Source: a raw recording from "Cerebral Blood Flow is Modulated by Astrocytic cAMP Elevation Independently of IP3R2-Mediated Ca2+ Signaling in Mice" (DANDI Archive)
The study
Astrocytes wrap the brain's blood vessels. The authors ask whether raising astrocyte cAMP changes vessel diameter, and whether this needs calcium release through the IP3 receptor type 2. bPAC, a bacterial enzyme that makes cAMP under blue light, was expressed in mouse cortical astrocytes by AAV.

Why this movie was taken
It is one of many recordings with blue-light pulses of different lengths, in bPAC and control mice; nobody chose it for what it shows, and it may be uneventful. Female C57BL/6j mouse, 11 weeks, ketamine-xylazine anaesthesia, somatosensory cortex from above, one-photon macroscope (560 nm excitation). Left: Pink Flamindo in astrocytes, which brightens as cAMP rises; vessels are dark, single cells are not resolved. Right: smoothed brightness change from the first 18 s (mid-grey none, white brighter, black dimmer; limits ±18.5%). Blue light is on from 18.9 to 21.9 s; the even flash then is light leaking into the camera. The clip is 150 frames, about 0.8 s apart (4 raw frames averaged each), 0 to 119.2 s, an excerpt of a longer recording. Blood volume, movement and bleaching also change brightness; none is corrected. Scale not recorded; the view may be rotated or mirrored.

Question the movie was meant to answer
Does the astrocyte cAMP signal change around a 3 s blue-light pulse, and if so when, where and for how long?

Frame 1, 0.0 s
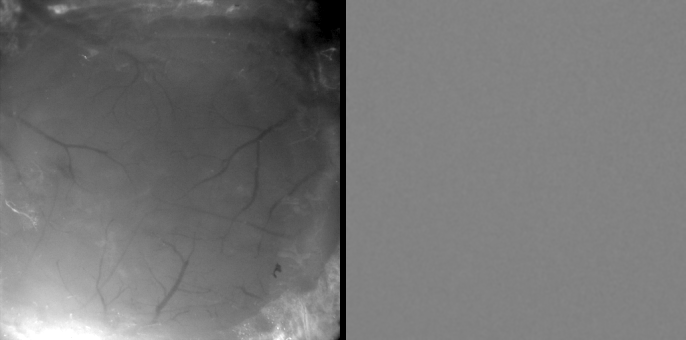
Cortical astrocytes here sit at rest, with their cAMP held steady by a balance between adenylyl cyclases, which make it from ATP, and phosphodiesterases, which break it down. Astrocytes tile the cortex, and their endfeet sheathe its arterioles, capillaries and venules, so a change in their chemistry could reach the smooth muscle and pericytes that set vessel diameter. Noradrenaline normally raises astrocyte cAMP through beta-adrenergic receptors [PMC6981284]; xylazine suppresses noradrenaline release, so that drive is probably low in this animal.

The blue pulse tests whether cAMP can be raised without any receptor. The recording is listed as a bPAC mouse, so light should start synthesis at once, and Pink Flamindo should brighten as cAMP accumulates, then fade as phosphodiesterases clear it. How many of the astrocytes express the enzyme, and how evenly, is not known.

For now, Pink Flamindo gives a diffuse glow summed over many astrocytes, crossed by branching surface vessels that stay dark because blood lacks the sensor and haemoglobin absorbs the light. The glow is stronger toward one edge, which may reflect uneven expression, illumination or tissue at the window margin rather than higher cAMP. The change map is uniformly neutral, so no region departs noticeably from its own baseline average, although this frame belongs to that baseline.

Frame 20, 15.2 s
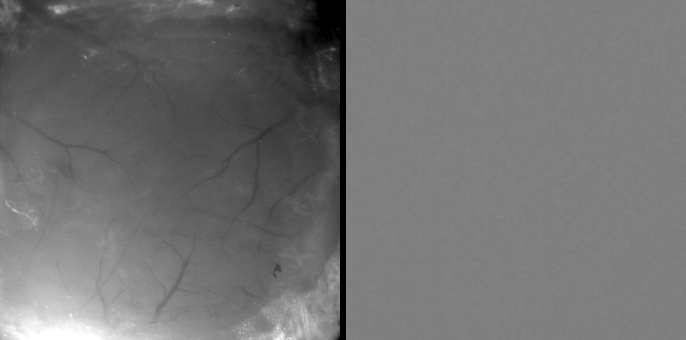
The astrocytes' cAMP stays level through the 15 s before the pulse, as far as this population-averaged signal can tell: Pink Flamindo holds close to its baseline average across the cortex, and no patch or wave of brightening appears. Production and breakdown are therefore probably balanced, with no large spontaneous noradrenergic surge, as expected under ketamine-xylazine. Small changes in single astrocytes or endfeet could still be lost in the summed glow.

The steadiness also shows that the 560 nm imaging light is not driving a visible rise in cAMP. That fits bPAC's flavin chromophore, which absorbs blue and hardly any light this far toward yellow, but a control mouse would look the same. Any bPAC activity in the dark would be part of this baseline and invisible to a relative measure.

The surface vessels keep their course and show no obvious change in calibre, so blood volume is not visibly disturbing the signal before the pulse.

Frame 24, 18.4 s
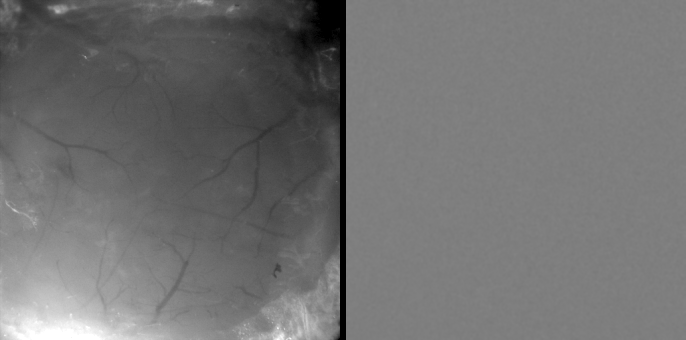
The astrocytes' cAMP does not visibly change over these last 3 s before the blue light: Pink Flamindo stays within about 0.2% of its baseline level across the cortex, with only fine noise that does not persist from one frame to the next. This latest moment falls just after the 18 s used as the reference, so its flatness is a slightly more independent sign that the resting state is holding.

The surface vessels also keep their calibre and position, and bleaching or blood-volume drift is too small to see over these few seconds. A clear rise after the pulse would therefore not simply continue a trend already under way. The resting signal cannot show how much cAMP the astrocytes contain: bPAC has a weak dark activity that raises resting cAMP in some other cells [PMC8522238], and a steady extra amount here would be hidden in the baseline.

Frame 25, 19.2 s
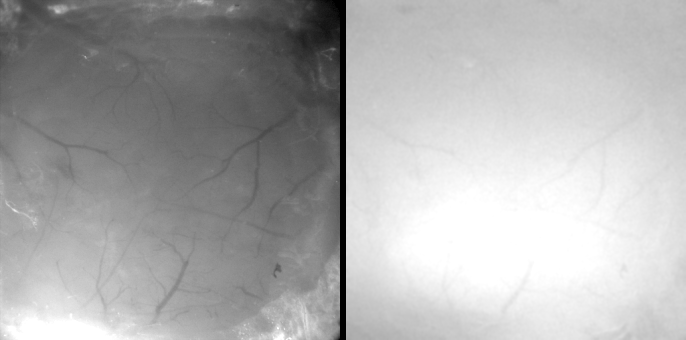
The astrocytes are now under blue light, so their bPAC should be starting to turn ATP into cAMP, but most of this jump is not yet cAMP. Brightness rises about 16% over the central cortex within one 0.8 s step, in the pattern of blue light leaking into the camera. Allowing for that leak, roughly 10%, leaves perhaps 5 to 6% that is probably an early Pink Flamindo rise. Such speed is plausible: in another bPAC mouse given only a 200 ms pulse, the sensor reached about two thirds of its peak within one to two seconds.

The jump is not quite even: it exceeds the map's limit over one broad patch of cortex, probably where the blue beam is strongest. If so, astrocytes there receive the largest dose. A larger relative leak can also come from a dimmer baseline glow, and blue-excited tissue autofluorescence could contribute.

The larger vessels brighten less than the tissue around them, probably because haemoglobin absorbs blue light strongly. They show no clear change in calibre, so this contrast is not evidence of dilation or constriction.

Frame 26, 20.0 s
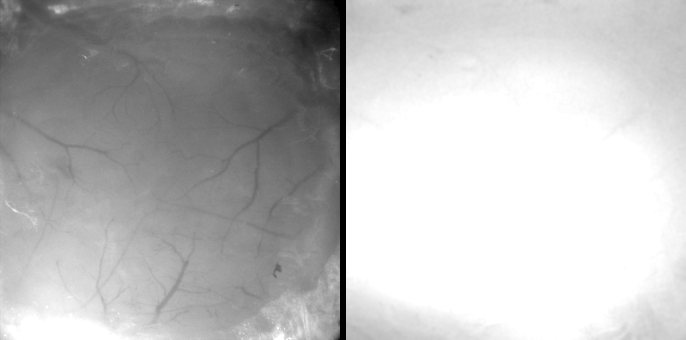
The astrocytes' bPAC has had about a second of light, and cAMP is probably accumulating fast. The leaked light should be steady while the lamp is on, yet the central cortex brightens by a further 7%, and this growth has a different shape from the first jump: it is centred more to one side and falls off toward the far margin. That is better explained by sensor binding new cAMP than by more leak. With the leak allowed for, the Pink Flamindo rise is about 13% over the central cortex.

The spread of the area beyond the map's limit is not by itself a travelling wave, because tissue that was just below the limit has been pushed past it. Direct activation of the mApple-based sensor by blue light is the main rival. It is probably minor: in HeLa cells with Pink Flamindo alone, blue light caused little increase [PMC5544736], and in a control mouse of the same study a 200 ms pulse left no rise once the light was off.

The vessels vanish from the map because it is clipped; in the direct view their calibre shows no clear change.

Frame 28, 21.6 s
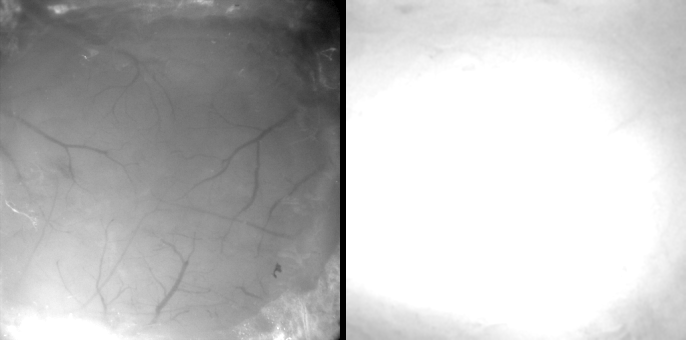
The astrocytes' cAMP signal appears to reach its plateau while the blue light is still on. The central cortex gains only about 3% more by 20.8 s, again mainly where the previous growth was, and with the leak allowed for the Pink Flamindo rise is then about 16%. A fast rise that flattens after about two seconds suggests that the sensor is nearing its ceiling rather than that synthesis has stopped, since bPAC should stay active as long as it is lit. In a 1 s pulse given to this same mouse, the signal reached a similar height, which supports a ceiling.

The area beyond the map's limit draws back slightly by 21.6 s. This loss has the pattern of the leak, at about three quarters of its full strength, because the light switches off during this average; it is not a fall in cAMP. A small contribution from direct blue-light activation of the sensor cannot be excluded: another mApple-based sensor, R-GECO1, brightens this way without its ligand [PMC3586699].

The surface vessels show no clear change in calibre.

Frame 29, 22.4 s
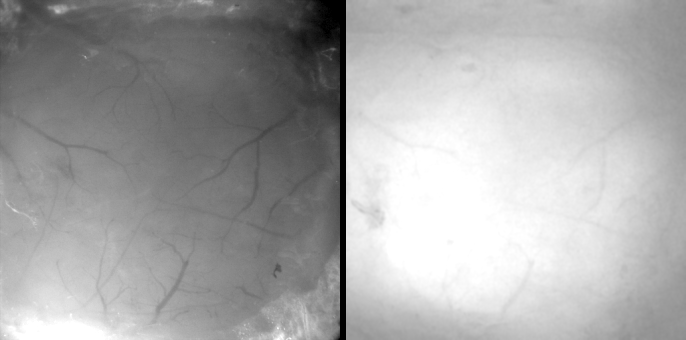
The astrocytes' Pink Flamindo signal now stands well above baseline although the blue light is off, which is what cAMP made during the pulse and not yet broken down would look like. The leak has gone within one step and contributes almost nothing to this average, yet the central cortex is still raised by about 16 to 17% and the margins by less. The increase exceeds the map's limit over one patch, on the side where the signal grew most during the light.

The larger vessels reappear in the map as lines of weaker change, as expected if the signal comes from sensor in the tissue around them.

Blue-light activation of the mApple-based sensor is now a weaker rival. In R-GECO1 it decays with a half-life under one second [PMC3586699], and a control mouse of the same study showed no rise left after a 200 ms pulse, although a 3 s control would be the proper match. The vessels show no clear change in calibre, so any cAMP rise has not yet visibly altered their tone.

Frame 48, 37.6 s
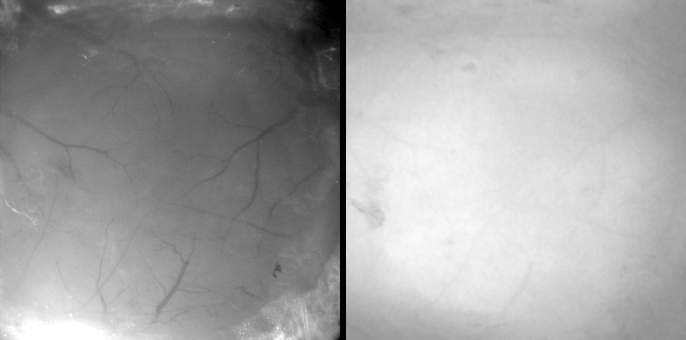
The astrocytes still hold extra cAMP nearly 16 s after the blue light ended: Pink Flamindo stays about 15% above baseline over the central cortex and 9% near one margin. For the first 2 to 3 s after the light, astrocytes toward that margin go on brightening, from 9.3 to 9.8%, which fits bPAC activity outlasting the light where the dose was lower. Over the same seconds the strongest patch loses one to two per cent and drops back within the map's limit. This early loss could include fading blue-light activation of the sensor. The whole field then declines very slowly, losing only about half a per cent at the centre from 28 s.

So flat a plateau fits a sensor near its ceiling while cAMP remains high. cAMP made by bPAC is the likely cause, because a control mouse of the same study shows no lasting rise, though its pulse was shorter.

The rise keeps the same broad pattern, so astrocytes probably responded locally to light rather than passing on a wave. Vessels stand out more against the brighter tissue in the direct view, but their widths stay within about 3% of baseline. Lower blood volume could brighten tissue too, but is unlikely to explain so large a rise.

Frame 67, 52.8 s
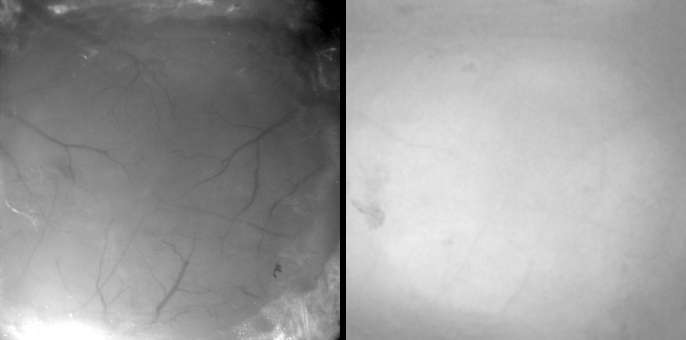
The astrocytes appear to be clearing their extra cAMP only slowly: 31 s after the light ended, the central cortex still holds about 85% of the rise seen at 37.6 s. In other work, bPAC's lit state decays over roughly tens of seconds, so synthesis should by now be much reduced, and the decline probably reflects phosphodiesterases gaining on it. The sensor probably exaggerates the persistence. In this same mouse a 1 s pulse raised Pink Flamindo as high as this 3 s pulse but was already fading faster by now, as expected if cAMP here rose beyond the range where the sensor can follow it. Bleaching could account for some of the fall.

The decline is gradual, with no second rise, but it is not uniform: astrocytes near one margin have lost about a quarter of their rise, against about 15% at the centre. This fits local synthesis and clearance after different light doses. In a control mouse the signal only drifted about 1% below baseline over the same time, so brief sensor photoactivation does not explain the rise, though that control had a shorter pulse.

The surface vessels still show no clear change in calibre, but small changes could be missed at this magnification.

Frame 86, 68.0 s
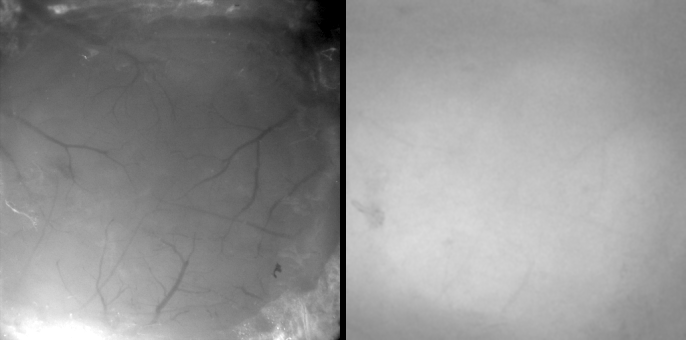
The astrocytes are still clearing cAMP 46 s after the light ended, and the fall is slightly quicker than over the preceding 15 s. Pink Flamindo declines steadily across the cortex, the centre losing about a fifth of its remaining rise and standing near 10% above baseline, while one margin has fallen to about 4%.

A quicker fall is what would be expected as cAMP leaves the range where the sensor is nearly saturated, helped by decay of bPAC's lit state, which leaves phosphodiesterases less opposed. Bleaching or blood-volume drift is a small part: in a control mouse of the same study the signal slipped by about 0.7% over this interval, against 2.6% here.

Recovery now follows a clear order, starting at that margin and reaching the centre later. A smaller rise does not explain it, because the opposite side of the cortex rose only a little more than this margin yet keeps about 70% of its rise, against about 40%. Astrocytes at the early margin probably received less blue light, made less cAMP and so cleared it sooner. The surface vessels show no clear calibre change.

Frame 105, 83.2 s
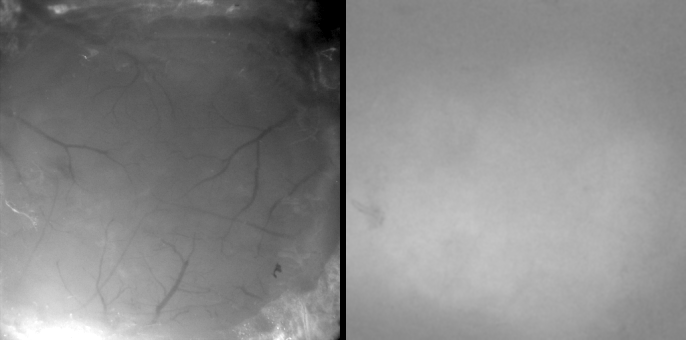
The astrocytes are now clearing cAMP faster relative to what remains: 61 s after the light ended, Pink Flamindo in the central cortex has lost a little under a third of the rise seen at 68.0 s, against about a fifth over the preceding interval. Central astrocytes remain about 7% above baseline, while those along one margin are nearly back, at less than 2%. A simple exponential would lose a constant fraction. The sensor leaving saturation is the likeliest reason, because a shorter pulse in this same mouse gave a rise of the same height that faded earlier; fading bPAC synthesis and blood volume could add to it.

The boundary of recovery moves inward from that margin, while the opposite side loses only about a fifth. From about 75 s a soft-edged patch near the end of one surface vessel falls slightly ahead of the tissue around it. Astrocytes there may clear cAMP sooner, or more local blood may be absorbing light.

The vessel lines fade from the map along with the tissue rise, as expected if they are gaps in a sensor signal. Their calibre shows no clear change.

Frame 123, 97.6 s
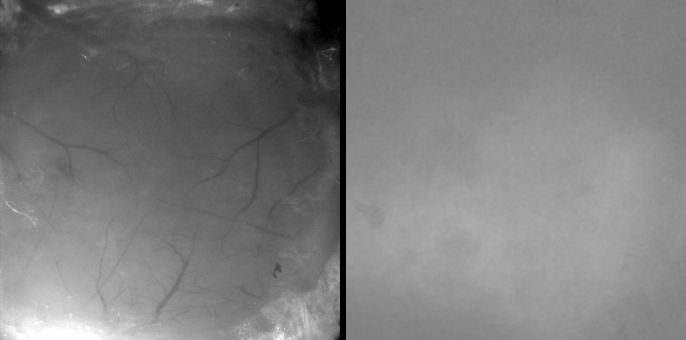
The astrocytes are now well into clearance, and cAMP is approaching its resting level: 76 s after the light ended, Pink Flamindo in the central cortex stands about 4% above baseline and has lost just over two fifths of the rise left at 83.2 s. That is a clearly larger share than the under one third lost before. It fits phosphodiesterases working against little remaining bPAC synthesis, read by a sensor that now follows cAMP more faithfully. Recovery is still incomplete, and the tissue near one margin is almost neutral.

The fall is smooth but strongly uneven. The cortex near the end of the surface vessel, which led the decline, has lost about 60% over this interval and blends into its surroundings; a second soft patch becomes clearer; and the opposite side of the cortex has lost only about 30%. Recovery thus sweeps gradually from one side to the other. This need not be a signal passing between astrocytes: in this same mouse a 1 s pulse was followed by recovery in the same order, which points to fixed local differences, probably in light dose, bPAC level or phosphodiesterase activity.

The surface vessels keep their calibre as far as can be seen, so a slow vascular change is not evident, though it is not excluded.

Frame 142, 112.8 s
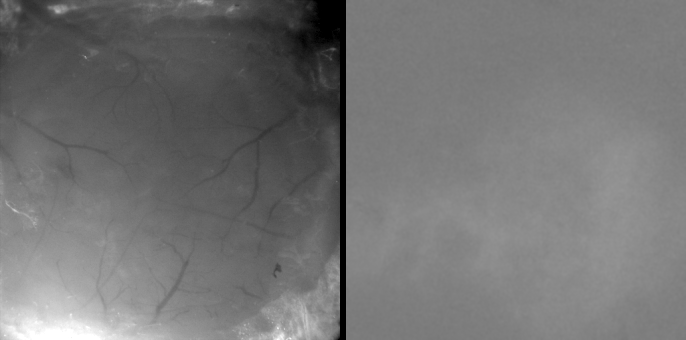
The astrocytes' cAMP appears to be nearly back to rest 91 s after the light ended: Pink Flamindo in the central cortex has lost about four fifths of the rise left at 97.6 s and is within 1% of baseline. A rise of about 2% persists toward one side, so recovery is close but not complete.

The fall is steady, without a sudden step. Over successive 15 s intervals the centre has lost a slightly growing amount, from about 2.3% to 3.2%, so the decline is neither exponential nor quite constant. A sensor leaving saturation as cAMP falls explains this well; fading bPAC synthesis or phosphodiesterases working near capacity could contribute. Drift now matters as well: the margin that recovered first has sunk about 0.7% below its baseline, more than the pre-pulse noise, and a control mouse of the same study was about 2% below by this time. Some of the apparent recovery is therefore probably bleaching or increased blood volume.

The early-falling patch beside the vessel has blended in, while the second stays faintly lower without spreading. The surface vessels show no clear calibre change.

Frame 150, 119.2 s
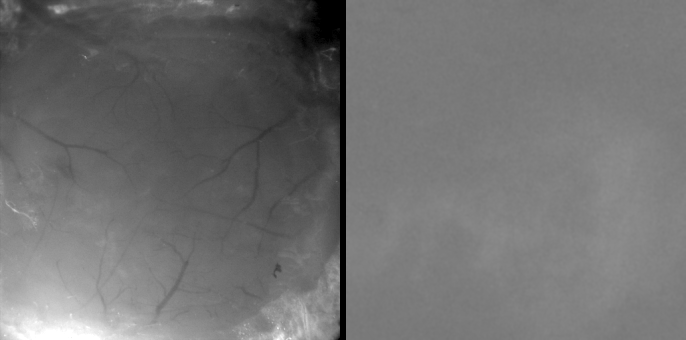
The astrocytes' cAMP is now close to rest by this measure, 97 s after the light ended. Over these 6 s Pink Flamindo reaches its baseline at the centre, leaving a rise of about 1% toward one side. The margin that recovered first is about 1% below baseline, and a control mouse of the same study was about 2% below by this time, so bleaching or more blood is probably making recovery look more complete than it is. A residual rise of one or two per cent at the centre could be hidden this way.

Across the movie, the signal is flat before the pulse, rises under the leaked light to a plateau within about two seconds, stays high for tens of seconds, and returns near baseline after about a minute and a half. Recovery runs in order from one margin to the opposite side. The order repeats in a shorter pulse in this mouse and follows the local strength of the blue leak, which fits bPAC making cAMP locally in proportion to light rather than a wave between astrocytes. A control mouse shows no lasting rise, though its pulse was only 200 ms. The vessel widths stay within about 3% of baseline, so the movie gives no clear sign of a vascular response, though smaller changes would be missed.

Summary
Astrocytes set their cAMP by balancing adenylyl cyclases against phosphodiesterases; bPAC, which this mouse is listed as carrying, adds a light-driven source that needs no receptor. From 0 to 18.4 s the Pink Flamindo signal was flat across the cortex, so no large spontaneous cAMP change was visible. During blue light (18.9 to 21.9 s) leaked light covered the response, but growth in a different spatial pattern from the leak shows the sensor probably rising within the first second and reaching its plateau by about 20.8 s. With the leak gone at 22.4 s, the signal stood 16 to 17% above baseline at the centre. It was still about 15% at 37.6 s and 12.5% at 52.8 s, then fell faster, to 7% at 83.2 s and about zero at 119.2 s.

The flat plateau suggests a sensor near its ceiling. Recovery was ordered, from one margin to the opposite side, and probably follows local light dose rather than a signal passing between astrocytes. The movie measures neither bPAC nor phosphodiesterase. The widths of the surface vessels stayed within about 3% of baseline.

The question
Answered for this mouse, with limits. The astrocyte signal rises with the pulse, probably within a second, is near plateau after about two seconds of light, falls to half about 55 to 60 s after the light ends, and is near baseline after about a minute and a half. It is largest over the central cortex, toward one side, and weaker toward the margins; it lasts longest on the opposite side.

cAMP made by bPAC is the likeliest cause. A 1 s pulse in the same mouse gave a similar height but a shorter rise, and a control mouse given 200 ms showed only the flash. A 3 s control is still needed to exclude lasting sensor photoactivation. Bleaching and blood volume are uncorrected: the control drifted about 2% below baseline by the end, so a small residual rise could be hidden at 119.2 s.

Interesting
1. The order of recovery is a fixed local property. Half-recovery ranges from about 64 s near one margin to 90 s toward the other side, and the same order follows a 1 s pulse in this mouse. It tracks the relative strength of the blue leak much better than the height of the rise. Astrocytes that receive more light probably make more cAMP and take longer to clear it; bPAC level and phosphodiesterase activity could add to this. The pattern is certain, its cause likely. A measured beam profile, expression mapping and a phosphodiesterase inhibitor would test it.

2. Dose sets duration more than height. The central loss grows from about 2.3% to 3.2% per 15 s instead of slowing as an exponential would, and a 1 s pulse reaches the same height but fades to half about 14 s earlier. A sensor near saturation explains both, though phosphodiesterases near capacity or lingering bPAC synthesis may contribute. Confidence is moderate, from one mouse. Sensor calibration and shorter pulses in the same animal would help.

3. A small spot beside a bright fibrous structure near one margin rises about a quarter less than its surroundings at 37.6 s and is still lower at 83.2 s. It may be autofluorescent meningeal tissue without sensor, diluting the relative change. The spot is clear, its identity a guess. Two-photon imaging or histology could identify it.

